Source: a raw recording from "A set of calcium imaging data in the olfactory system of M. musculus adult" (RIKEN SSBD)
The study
The authors use in vivo two-photon GCaMP imaging at several levels of the adult mouse olfactory system (sensory neuron cell bodies, their axon terminals in glomeruli, mitral/tufted cells) to compare activity during nasal airflow and during odors at several dilutions.

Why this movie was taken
It is one of many recordings, apparently one trial of a cineol series (1:100, from the file name), in a living tracheotomized mouse. GCaMP3 reports calcium in mitral/tufted cells, inferred to be dendrites in glomeruli. Artificial sniffing is inferred at one cycle per 0.6 s. Both panels show the same 509 x 509 µm field. Left: fluorescence, gray. Right: dF/F against the mean of 48-53 s; black no change, red +30%, yellow +80%, white +150% or more, blue -25%, cyan -50%. There are 88 frames, 0.429 s apart, from 39.9 to 77.3 s of an 81 s recording. Stimulus times are not recorded; odor onset near 55 s is inferred from other trials, and its end is unknown. Frames are a 3-frame running mean, blurred, without motion or bleaching correction. Single sniffs cannot be resolved; fast flicker or banding may be aliasing. The trial was not chosen for its content and may be uneventful.

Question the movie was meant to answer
Does mitral/tufted cell calcium change around the presumed cineol presentation, and if so where, when and in which direction?

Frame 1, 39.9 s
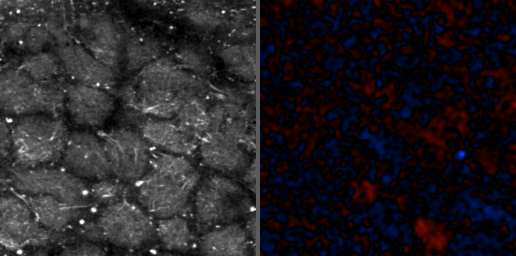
This is the glomerular layer of a living mouse's olfactory bulb, where mitral and tufted cells spread their apical dendritic tufts to receive smell input. Each rounded territory, many of them 70-110 µm across, is probably one glomerulus filled with GCaMP3-labelled dendrites. Bright strands within them are likely dendrite shafts, and the dim borders probably hold unlabelled periglomerular cells and vessels. Most compact bright spots are only 4-9 µm across, so they are more likely autofluorescent granules or dendrites seen end-on than tufted cell bodies.

From other work, sensory neurons expressing the same odorant receptor converge on the same few glomeruli and excite these dendrites with glutamate, while local interneurons restrain them. Airflow alone can drive some sensory neurons, so artificial sniffing may keep certain glomeruli active without odor. Cineol should add input to a receptor-specific subset and may suppress others through inhibition.

At present, about 15 s before the presumed odor, the network appears to be at an uneven baseline. Most territories differ little from their 48-53 s reference, but one small glomerulus and a small patch of neuropil hold about 8% more calcium signal, and a cluster of strand-rich glomeruli about 4%. A speck about 5 µm across beside that cluster is lower. These differences probably reflect spontaneous or airflow-driven activity, though one frame cannot exclude slow drift or tissue movement.

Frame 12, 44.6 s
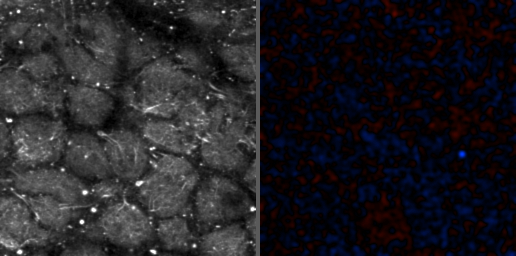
Individual glomeruli are producing brief calcium transients at different times, before the presumed odor. The small glomerulus noted earlier stays active, at up to about +13%, until about 42.9 s, then returns to baseline by 43.8 s, while the small neuropil patch fades sooner. A larger neighbouring glomerulus, slightly below its reference at first, rises to about +9% across most of its territory at 42.5 s and is nearly back by 43.8 s. A fourth then shows a weaker rise that persists at 44.6 s.

Each transient largely respects a glomerular border while the anatomy stays still, which argues against drift or tissue movement. In other work, sister mitral/tufted dendrites are synchronized by shared receptor input, glutamate spillover and gap junctions, so these are probably spontaneous or airflow-evoked bursts, ended by falling input or local inhibition. Their link to single sniffs cannot be resolved.

The 5 µm speck remains steadily low, so it may simply be brighter during the later reference period. It is too small to stand for an inhibited cell body.

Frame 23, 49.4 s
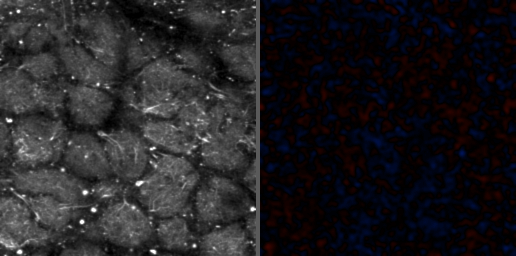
Glomeruli continue to produce weak, staggered calcium rises before the presumed odor, then settle near reference. The glomerulus already active at 44.6 s lapses by 45.9 s and rises again, by about 4%, around 46.8-47.2 s. The strand-rich cluster rises modestly around 46.3 s, and the larger neighbour that fired at 42.5 s, partly dark in its interior, is raised from about 46.3 to 48.1 s. A separate strand-rich glomerulus across the field peaks near 47.6 s. All are close to reference by 48.5-49.4 s, although these frames lie within the reference window, so near-zero values do not show that input has stopped. The staggered timing fits separate bouts of airflow-driven or spontaneous input to each glomerulus. Beneath them the whole field ripples by less than 1% with a period near 4 s, probably aliased sniffing or pulsation, which is too small to make the bouts.

The 5 µm speck beside the cluster brightens gradually from about 46.5 s, with no matching change around it. A small bright structure entering the focal plane would explain this at least as well as rising calcium.

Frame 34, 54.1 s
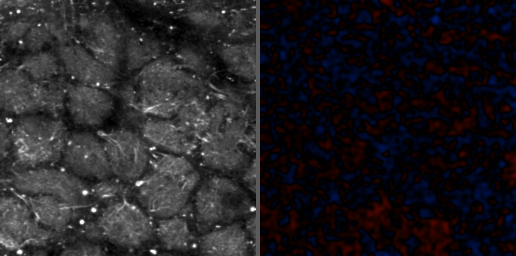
Before the presumed odor, individual glomeruli are still taking turns with weak calcium rises of only about 3-4%. The partly dark glomerulus rises across much of its territory at 50.2 s, falls by 51.1 s and stays slightly below reference through 53.2 s. Local inhibition could produce such a dip, but its own rise falls within the reference window and lifts the mean, so the dip need not mean suppression. The glomerulus with a branching strand at its border, active earlier at 44.6 s, is also raised at 50.2 s and again, mainly near the strand, at 54.1 s. The small round glomerulus beside it is raised at 51.9-52.4 s, near or below reference at 53.2 s and raised again at 54.1 s. A different glomerulus, entered by a stem-like dendrite, brightens along that stem by about 4% at 50.6-51.5 s, which raises the stem's own reference. Such recurrence suggests intermittent airflow-driven or spontaneous input, and it means a weak rise just after 55 s could not be credited to cineol by itself.

The 5 µm speck crosses its reference and stays above it from about 51 s. This slow climb differs from the brief glomerular bursts and fits a small structure moving into focus at least as well as calcium entry.

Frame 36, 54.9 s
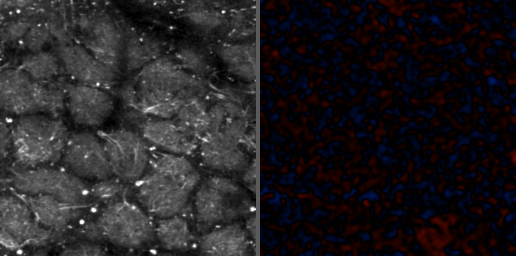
The small round glomerulus keeps its dendrites active while its neighbour with the branching strand seems to quiet, which suggests that the two are driven at least partly independently. Both are raised by about 3-4% at 54.5 s. By 54.9 s the branching-strand glomerulus is back near reference, but the small round one holds about +5% across most of its territory. Sister dendrites there are probably still receiving shared input, while input to the neighbour may have lapsed or been curbed by local inhibition. The difference is only slightly larger than the usual fluctuation of these territories. Because this rise was already present at 54.1 s, it is better read as a continuing baseline bout than as the start of a cineol response.

The partly dark glomerulus is weakly below reference at 54.1-54.5 s and back by 54.9 s. That could be relief from brief inhibition or renewed airflow-driven input, though the change is close to the noise. No new glomerulus has clearly been recruited as the presumed odor onset approaches.

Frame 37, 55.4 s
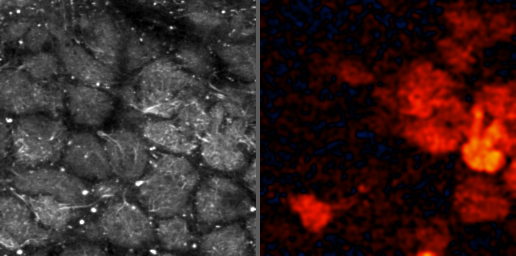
Many glomeruli now switch on almost together, the first change clearly beyond the staggered baseline bouts and probably the start of the cineol response. Between 54.9 and 55.4 s, dendritic calcium rises most, to about +50%, in one glomerulus beside the strand-rich cluster and in branches leading from it. The cluster itself, a small glomerulus across the field and territories near the field's edge also rise, the partly dark glomerulus more weakly. The synchrony fits sensory axons releasing glutamate onto several receptor-specific glomeruli at once, with calcium entering through glutamate receptors and voltage-gated channels. Two other trials of this series switch on the same glomeruli in the same 0.4 s step, so the drive is locked to the protocol rather than a chance burst.

The response is selective: the glomerulus entered by the stem-like dendrite and several others stay near reference, the small round one rises only to about +12%, and none is clearly suppressed. Sharp borders and stable anatomy argue against movement. A timed airflow change could still contribute, because no air-only trial is available, and frame averaging understates the rise and blurs its onset.

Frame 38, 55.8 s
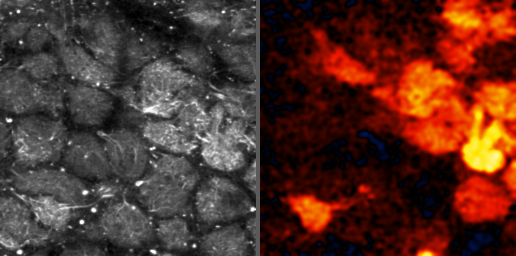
The presumed cineol response strengthens within the glomeruli that switched on at 55.4 s, which argues against another short baseline bout. In the leading glomerulus, the tuft reaches roughly +95% and the thick branches leaving it about +65%, rising together. Spikes spreading back through the dendrites of its mitral/tufted cells, added to continuing glutamate input, could explain this. The strand-rich cluster and the territories near the field's edge reach about +30-60%, and the partly dark glomerulus about +30%. An elongated territory beyond the cluster, barely raised before, is now clearly recruited. Its lag need not mean weaker input: across the field, territories at one end all appear to start later, as expected if each frame is read line by line and samples them first. In the small glomerulus across the field, a slender process leading away also gains calcium, consistent with a dendrite joining its tuft.

The small round glomerulus joins only weakly, at about +14%, and part of that may be glow from a bright neighbour at the field's edge. The stem-like dendrite and part of a glomerulus near the partly dark one dip slightly below reference, perhaps early lateral inhibition, but still close to noise. Averaging across frames smooths the climb, so the true rise may be faster.

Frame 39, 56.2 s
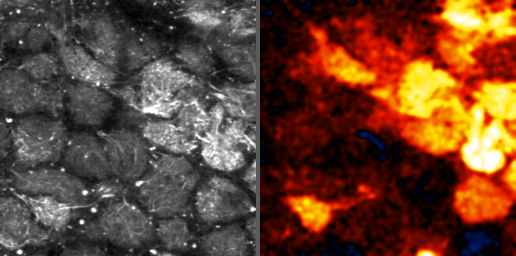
Cineol-recruited mitral/tufted dendrites are probably still loading calcium faster than they clear it, with no plateau yet. The same glomeruli simply climb further: the leading tuft and its thick branches reach about +110-140%, and higher locally, the strand-rich cluster about +65-95%, and the partly dark glomerulus about +50%. Repeated sniff-driven glutamate release and firing could sum this way, because GCaMP3 decays slowly relative to a 0.6 s sniff. Within the cluster, one glomerulus still lags its neighbour, so input strength probably differs between them.

The elongated territory strengthens to about +65%, and neuropil between it and the cluster now rises weakly. This could be a less sensitive glomerulus or passing dendrites, though out-of-focus light from active neighbours could contribute. Weak members also appear: the separate strand-rich glomerulus reaches about +9% and the broad one bordering the small distant glomerulus about +12%.

The stem-like dendrite lies about 4% below reference, deepest at its tip, and the glomerulus below the partly dark one about 3%. Lateral inhibition is possible, but in other work calcium suppression in mitral/tufted dendrites nearly always accompanied reduced glutamate input (PMC8059884). The stem's own rise at 50.6-51.5 s also raised its reference, and it was almost as low before 45 s.

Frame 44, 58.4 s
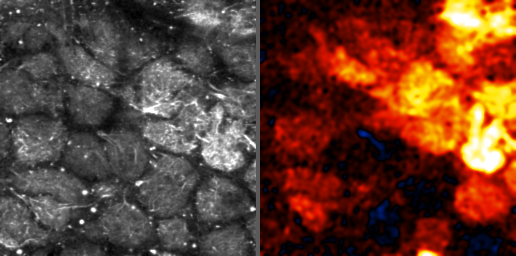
The cineol-responsive glomeruli now part ways: some sustain their calcium while others adapt. The leading tuft fills to about +145% by 57.1 s and remains near there at 58.4 s, as does a territory at the field's edge, so strong input or firing probably continues. The tuft's thick branches ease from about +130% to +115%. The small glomerulus across the field falls steadily from about +65% to +30%, and its slender process fades with it. The strand-rich cluster, elongated territory and partly dark glomerulus peak around 56.7 s, slightly later, and lose less. Because others stay high, simple odor removal is unlikely. Sensory adaptation or inhibition of axon terminals and dendrites could differ between glomeruli, and in other work glutamate input itself ranges from sustained to rapidly adapting (PMC8059884).

Weak responders keep building. The separate strand-rich glomerulus climbs to about +16%, the small round one holds about the same, and the broad one dips at 57.5 s, then rebounds to +17%. All three began within a second of the main onset, so they are better read as weak cineol responses than as unrelated bouts.

The stem-like dendrite's dip deepens to about -6%, and -10% at its tip, while part of the branching-strand glomerulus falls slightly at 58.0-58.4 s. Lateral inhibition or reduced input could explain this, but another trial lacks the stem's dip.

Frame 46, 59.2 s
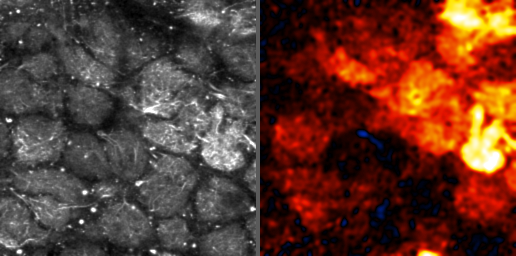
Most cineol-responsive glomeruli are now losing calcium, so their mitral/tufted dendrites are probably clearing it faster than weakening input and firing can replace it. The strand-rich cluster slips from about +55-70% to +45-55%, and the partly dark glomerulus from about +35% to +25%. The small glomerulus across the field fades to about +20% and its broad neighbour to about +14%. The small round territory by the edge slips only from about +16% to +12%, so its weak response continues. Even the leading tuft and its branches ease slightly, most clearly at 59.2 s, though its core stays near the top of the scale, which can hide change there.

The separate strand-rich glomerulus instead strengthens slightly to about +18%, so the decline is not field-wide. Receptor adaptation and presynaptic inhibition fit, but falling odor delivery cannot be excluded.

The stem-like dendrite stays low, while the dip in the glomerulus below the partly dark one disappears, suggesting waning inhibition or only noise.

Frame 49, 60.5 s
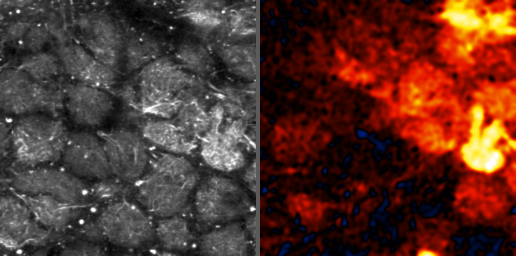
Cineol-recruited glomeruli keep losing calcium gradually over these 1.3 s, with the most strongly driven dendrites holding out longest. The strand-rich cluster eases to about +40-45% and the elongated territory to about +30%, while the leading tuft stays near +120% and its main branches near +90%. Neighbouring neuropil falls more visibly, so input to the leading tuft probably still sustains firing. Adaptation or presynaptic inhibition could explain the spread, but a fading odor could too if strongly driven glomeruli respond to lower concentrations.

The separate strand-rich glomerulus drops from about +18% to +12%, mostly by 60.5 s, but stays well above baseline, so its weak response dips rather than ends. The broad glomerulus nears baseline, while the partly dark one holds about +25%.

The stem-like dendrite remains about 5% below reference, and its finer branches stay at reference. Persistence along one dendrite favours reduced input or inhibition over random noise, although its raised reference still matters.

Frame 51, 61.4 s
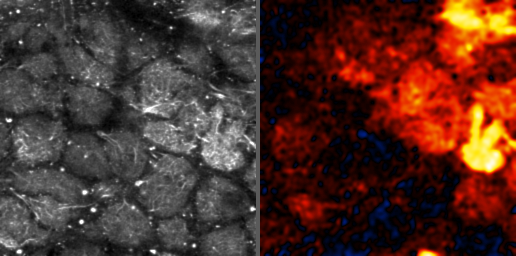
Decay now reaches even the most strongly driven mitral/tufted dendrites. The core of the leading tuft slips steadily from near the top of the scale, and the tuft averages about +105% by 61.4 s, while its thick branches hold better. Since the core is no longer saturated, this decline is real, though still shallow. Continuing input probably keeps calcium entry just below clearance. The strand-rich cluster eases only slightly, to about +35%, and the partly dark glomerulus, which had held out, drops from about +23% to +17%. This slow, graded fall fits adaptation or presynaptic inhibition better than abrupt odor removal, although a gradual washout remains possible.

The stem-like dendrite stays about 5% low, while its glomerulus, the branching-strand glomerulus below and the one beneath the partly dark glomerulus average within about 2% of reference. The speckled dips there are therefore too small to establish lateral inhibition; noise or baseline bouts that raised the reference could produce them.

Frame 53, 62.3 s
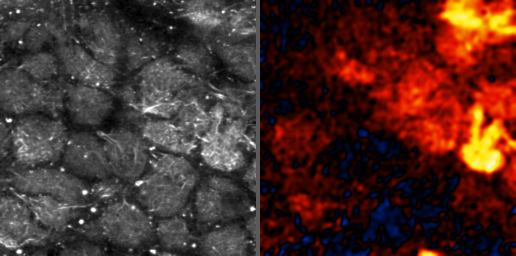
Excitation keeps draining from the cineol-recruited glomeruli, slowly and unevenly. The partly dark glomerulus loses most in proportion, from about +17% to +8%, so its input has weakened greatly. The strand-rich cluster eases to about +30%, and the leading tuft shows a local deficit in its core while its other parts and branches stay near +70-130%. Input or clearance may differ within that tuft, though noise could shape so small a patch. The elongated territory holds near +25% as neuropil around it dims, suggesting its own continuing input rather than light spilling from neighbours.

The separate strand-rich glomerulus, weakly recruited since about 56 s, stops declining and holds at about +10-12% through much of its territory. It has not returned to baseline since the response began, so this is more likely a sustained weak cineol response than a new airflow-driven bout.

A weak dip of about 3% appears in the branching-strand glomerulus, while the large glomerulus below the cluster stays at reference. Lingering inhibition or lost airflow drive fits, but the change is close to noise.

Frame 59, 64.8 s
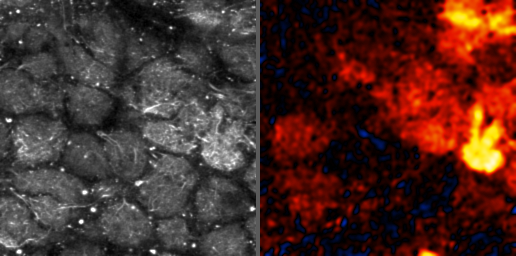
Excitation in the cineol-recruited glomeruli keeps waning, while weakly driven and undriven glomeruli fluctuate. The elongated territory, which had held out, slips from about +26% to +19%, and the field-edge territories dim. The leading tuft and its branches barely change, so input there probably still nearly balances calcium clearance.

The branching-strand glomerulus keeps its shallow dip until 64.0 s, then returns close to reference by 64.8 s. Steady bleaching would not reverse like this, so relief from inhibition or a small return of airflow-driven input is more likely. The stem-like dendrite itself stays about 4% low; its earlier bout still inflates its reference.

The separate strand-rich glomerulus stays level around 63.1-63.5 s, then fills more evenly to about +15% from 64.0 s. The broad glomerulus beneath it returns to about +12% from 64.4 s. Both had risen with the odor response, and the broad one brightens near 64 s in two other trials too. These second rises therefore look like waxing of a weak cineol response, perhaps paced by airflow, rather than chance bouts.

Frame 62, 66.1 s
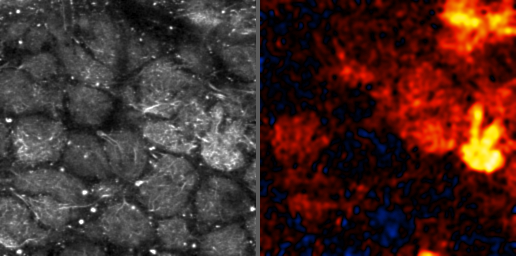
Strongly cineol-driven glomeruli hold their calcium while the branching-strand glomerulus sinks below reference. The leading tuft stays near +85-100% and its thick branches near +60-70%, and the field-edge territories waver around +75-80% without a trend. Input there still seems to match calcium clearance, so the odor, or activity that outlasts it, has probably not ended.

The branching-strand glomerulus develops a coherent dip of about 3% on average, deeper in its core, appearing by 65.3 s and filling much of the core from 65.7 s. The glomerulus entered by the stem-like dendrite stays at reference, though the stem remains slightly low. A dip confined to one glomerulus fits inhibition or lost airflow-driven input better than bleaching. In other work suppressed mitral/tufted calcium usually accompanied reduced glutamate release onto the dendrites (PMC8059884), which favours lost input.

The separate strand-rich glomerulus peaks near 65.7 s at about +17%, then eases, while the broad one beneath it shrinks to a faint strip. Their weak responses therefore fluctuate independently.

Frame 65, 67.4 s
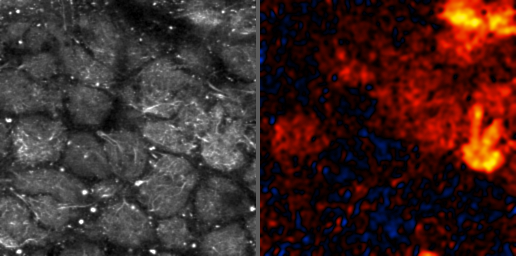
Input to the leading cineol glomerulus has probably weakened sharply, ending the near-balance between calcium entry and clearance. The tuft and its thick branches barely change until 66.6 s, ease at 67.0 s, then drop together to about +60% and +45% by 67.4 s. The strand-rich cluster and neighbouring neuropil decline over the same interval, from about +22-34% to +16-19%. Such a concerted, steeper fall fits odor withdrawal better than the earlier slow adaptation did, with the residual signal partly reflecting GCaMP3's slow decay. The field-edge territories farthest from the tuft still hold nearly steady. Those same territories also appeared to switch on late, so line-by-line reading of each frame, which samples them first, explains both lags more simply than odor lingering on their receptors.

Unrecruited glomeruli do not rebound as this excitation falls. The dip in the branching-strand glomerulus deepens to about -5% at 67.0 s and then becomes shallower, and the stem-like dendrite stays about 4% low. Any inhibition or lost airflow-driven input behind these dips is therefore still present, but weak.

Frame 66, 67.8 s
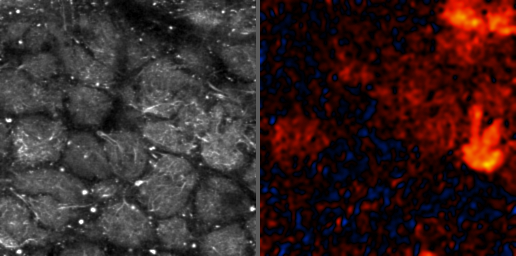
The cineol-recruited glomeruli now lose excitation together, making a shared loss of odor drive more likely than a failure confined to the leading glomerulus. Its tuft falls from about +60% to +45% and its thick branches from about +45% to +30%, and the strand-rich cluster and elongated territory from about +16-19% to +11-12%. The distant field-edge territories, the holdouts at 67.4 s, drop too, from roughly +70% to +45% in the brightest. With glutamate input reduced, dendrites are probably pumping out calcium faster than it enters. Because GCaMP3 decays slowly and frames are averaged, firing may have dropped earlier and more sharply than this signal shows.

The separate strand-rich glomerulus slips only from about +13% to +11%, so the fall is not a field-wide dimming; its weak response is simply leaving more slowly. The stem-like dendrite begins to return from about -4% to -2%, and the dip in the branching-strand glomerulus breaks up, so any remaining inhibition there is weak.

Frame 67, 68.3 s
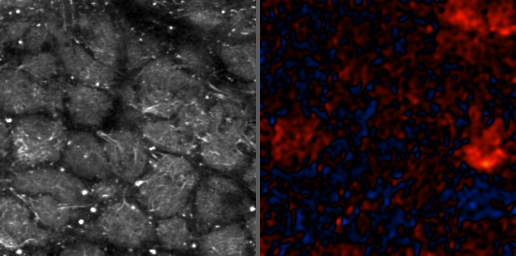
The cineol response is now collapsing across the recruited glomeruli, supporting a shared loss of odor drive. The brightest distant field-edge territory falls from about +45% to +20%, while the strand-rich cluster, elongated territory and intervening neuropil nearly reach reference. Losing half the signal in 0.4 s is plausible for GCaMP3 decay with little new calcium entry. The leading tuft retains about +23%, more in its lower strands, but its thick branches drop further, to about +9%. Back-propagating spikes may have stopped while some glutamate input lingers in the tuft, or the tuft's strands may clear calcium more slowly.

The separate strand-rich glomerulus also declines, to about +9%, but more gradually, so input or calcium clearance there outlasts the common fall.

The partly dark glomerulus, just below the leading tuft and excited earlier by cineol, sinks to about -5% across much of its territory. Such an undershoot could reflect adapted sensory neurons, lingering inhibition or reduced airflow-driven input. The stem-like dendrite comes back to within about 1% of reference as excitation falls, which would fit relief from odor-linked suppression, though its tip remains lower and the change is small.

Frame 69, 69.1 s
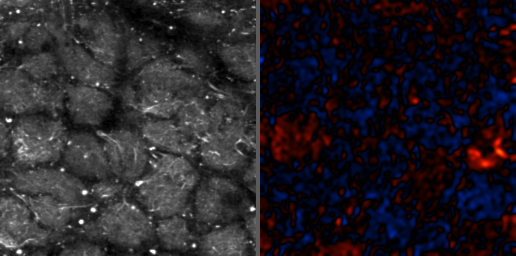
The cineol response has nearly ended: with odor drive apparently gone, most recruited dendrites have cleared their extra calcium. The distant field-edge territories fall from about +20% to near reference, mostly by 68.7 s. The strand-rich cluster slips just below reference, the territory above the leading tuft to about -5%, and the partly dark glomerulus stays near -6%. An undershoot after excitation could come from lingering inhibition, adapted sensory neurons or afterhyperpolarization. Territories that responded little stay near reference, so bleaching adds little.

The leading tuft loses its diffuse signal but keeps about +25-40%, with brighter points, in a few strands, and one curved process even brightens slightly. This weakens my earlier idea that fine tuft input outlasted activity in thick dendrites. A few mitral/tufted cells may still fire, or clear calcium slowly in thick shafts, but the process also looks sharper, so a small focal shift is possible.

The separate strand-rich glomerulus eases to about +6%, trailing the collapse rather than ignoring it. The glomerulus with the branching strand dips again from 68.7 s, to about -4%, without rebound.

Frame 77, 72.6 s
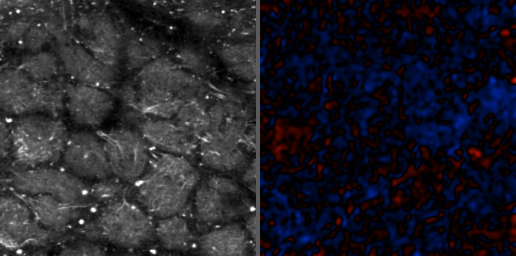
The last cineol-driven activity dies away in the leading tuft, and part of the recruited network settles below baseline. Its strands stay prominent until about 69.6 s, weaken to roughly +12-17% by 70.4 s, then fade slowly, one keeping about +14%. The curved process loses its signal almost completely. That late drop suggests a few mitral/tufted cells kept firing briefly after most input ended, with calcium clearance following, although a small focal shift could also dim so fine a process.

The territory above the leading tuft settles near -7 to -8% and the strand-rich cluster near -4 to -5%, more continuously than before, while the partly dark glomerulus deepens to about -9% at 71.7 s and then eases. Two other trials of the series show the same areas sinking, so the undershoot is repeatable. Adapted sensory neurons are a likely cause, since longer odor exposure is known to weaken glomerular responses through peripheral adaptation (PMC4585128), though lingering inhibition is possible. Little-driven glomeruli stay within about 2% of reference, so bleaching is minor.

A field-edge glomerulus rises by about 5-8% from 69.6 to 70.9 s, probably a baseline-like bout. The large glomerulus below the cluster changes by only about 4%, near noise. The separate strand-rich glomerulus holds about +4%, brighter on one side, the slow tail of its response.

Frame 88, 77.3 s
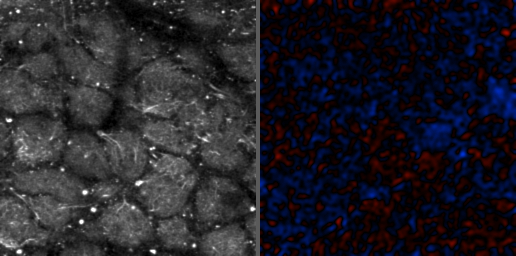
The bulb returns to baseline-like, glomerulus-by-glomerulus activity, while parts of the cineol-recruited network stay low. The separate strand-rich glomerulus loses its remaining rise by about 74 s, ending a weak response that outlasted the others by several seconds, and the leading tuft's remnant only flickers near the noise.

The glomerulus with the branching strand dips to about -6% at 74.7-76.0 s, recovers from 76.4 s and is back at reference by 77.3 s. The stem-like dendrite and its glomerulus rise to about +3%, and the partly dark glomerulus nears reference. Part of this rise is a field-wide upswing of about 1.5%, probably the weak 4 s ripple seen before the odor, but the branching-strand glomerulus recovers by more. Bleaching alone cannot reverse, so fading inhibition or renewed airflow-driven input is likelier there.

The territory above the leading tuft stays near -9% and one glomerulus in the strand-rich cluster near -6%, about 9 s after the collapse. That favours adapted sensory input or prolonged inhibition over brief afterhyperpolarization.

The 5 µm speck beside the cluster, which had brightened before the odor, vanishes near 75.5 s almost within one frame, while the dendrites around it do not change. Such an abrupt loss in so small a structure fits movement out of focus better than calcium decay.

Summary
In the olfactory bulb, mitral and tufted cells gather smell input through dendritic tufts in glomeruli, each fed by sensory neurons sharing one receptor type, while local interneurons restrain them. From 39.9 to 54.9 s, single glomeruli produced weak, staggered calcium bouts of up to about 13%, probably airflow-driven or spontaneous. Between 54.9 and 55.4 s, many rose almost together, most strongly a leading glomerulus with its thick branches, then the strand-rich cluster, field-edge territories and a small distant glomerulus. The leading tuft averaged about +145% by 57.1 s. The small distant glomerulus fell to about +20% by 59.2 s, whereas the leading tuft and field-edge territories declined slowly, suggesting unequal adaptation or inhibition. A separate strand-rich glomerulus joined weakly and stayed at about +10-18% throughout. From 67.0 to 69.1 s, the recruited glomeruli lost calcium together, probably because odor drive ended. Afterwards, several responders sank to about -4 to -9%, and two areas stayed there at 77.3 s, while baseline-like activity resumed elsewhere.

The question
Largely answered. Calcium clearly rises around the presumed cineol onset: frames at 55.4 and 55.8 s show a near-synchronous, glomerulus-bounded increase far above the earlier bouts, strong at 60.5 s, still present at 67.4 s and gone from most responders by 69.1 s. Two other cineol trials of the same field repeat the onset, the map and the collapse at the same times, so the drive is locked to the protocol. The rise is strongest in the leading glomerulus and field-edge territories, intermediate in the strand-rich cluster and elongated territory, and absent or weak in many others. The post-response undershoot also repeats across trials and exceeds the 1-3% drift of little-driven glomeruli, so it is probably real. Decreases during the odor are doubtful: the dip along the stem-like dendrite is only about 5%, depends on the reference and is missing from one trial. Without stimulus times or an air-only control, cineol remains the probable, unproven cause.

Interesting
1. Glomeruli recruited together keep different time courses: the small distant one loses two thirds of its rise by 59.2 s, whereas the leading tuft persists to about 67 s, and the same order repeats in two other trials. Receptor affinity, adaptation or presynaptic inhibition could differ; in other work glutamate input itself varies this way (PMC8059884). The difference is clear here, its cause unknown. Test: a concentration series imaging axon terminals and mitral/tufted dendrites, with GABA-B receptors blocked.

2. The territory above the leading tuft and part of the strand-rich cluster remain about 6-9% below reference some 9 s after the collapse. Adapted sensory neurons could be losing airflow drive, as peripheral adaptation outlasts long odor exposure (PMC4585128), or inhibition could linger. Confidence is good that the dip is real, low on mechanism. Test: a longer recording with bleaching correction and airflow paused after odor.

3. The separate strand-rich glomerulus rises within a second of the main onset, wavers around +10-18% without returning to baseline, and decays slowly until about 74 s. Two other trials show the same sustained rise, so a weak cineol response is fairly sure. Why it hardly adapts and clears slowly is unknown; weakly activated receptors or lasting local excitation are guesses. Test: lower and higher dilutions, with axon-terminal imaging of that glomerulus.

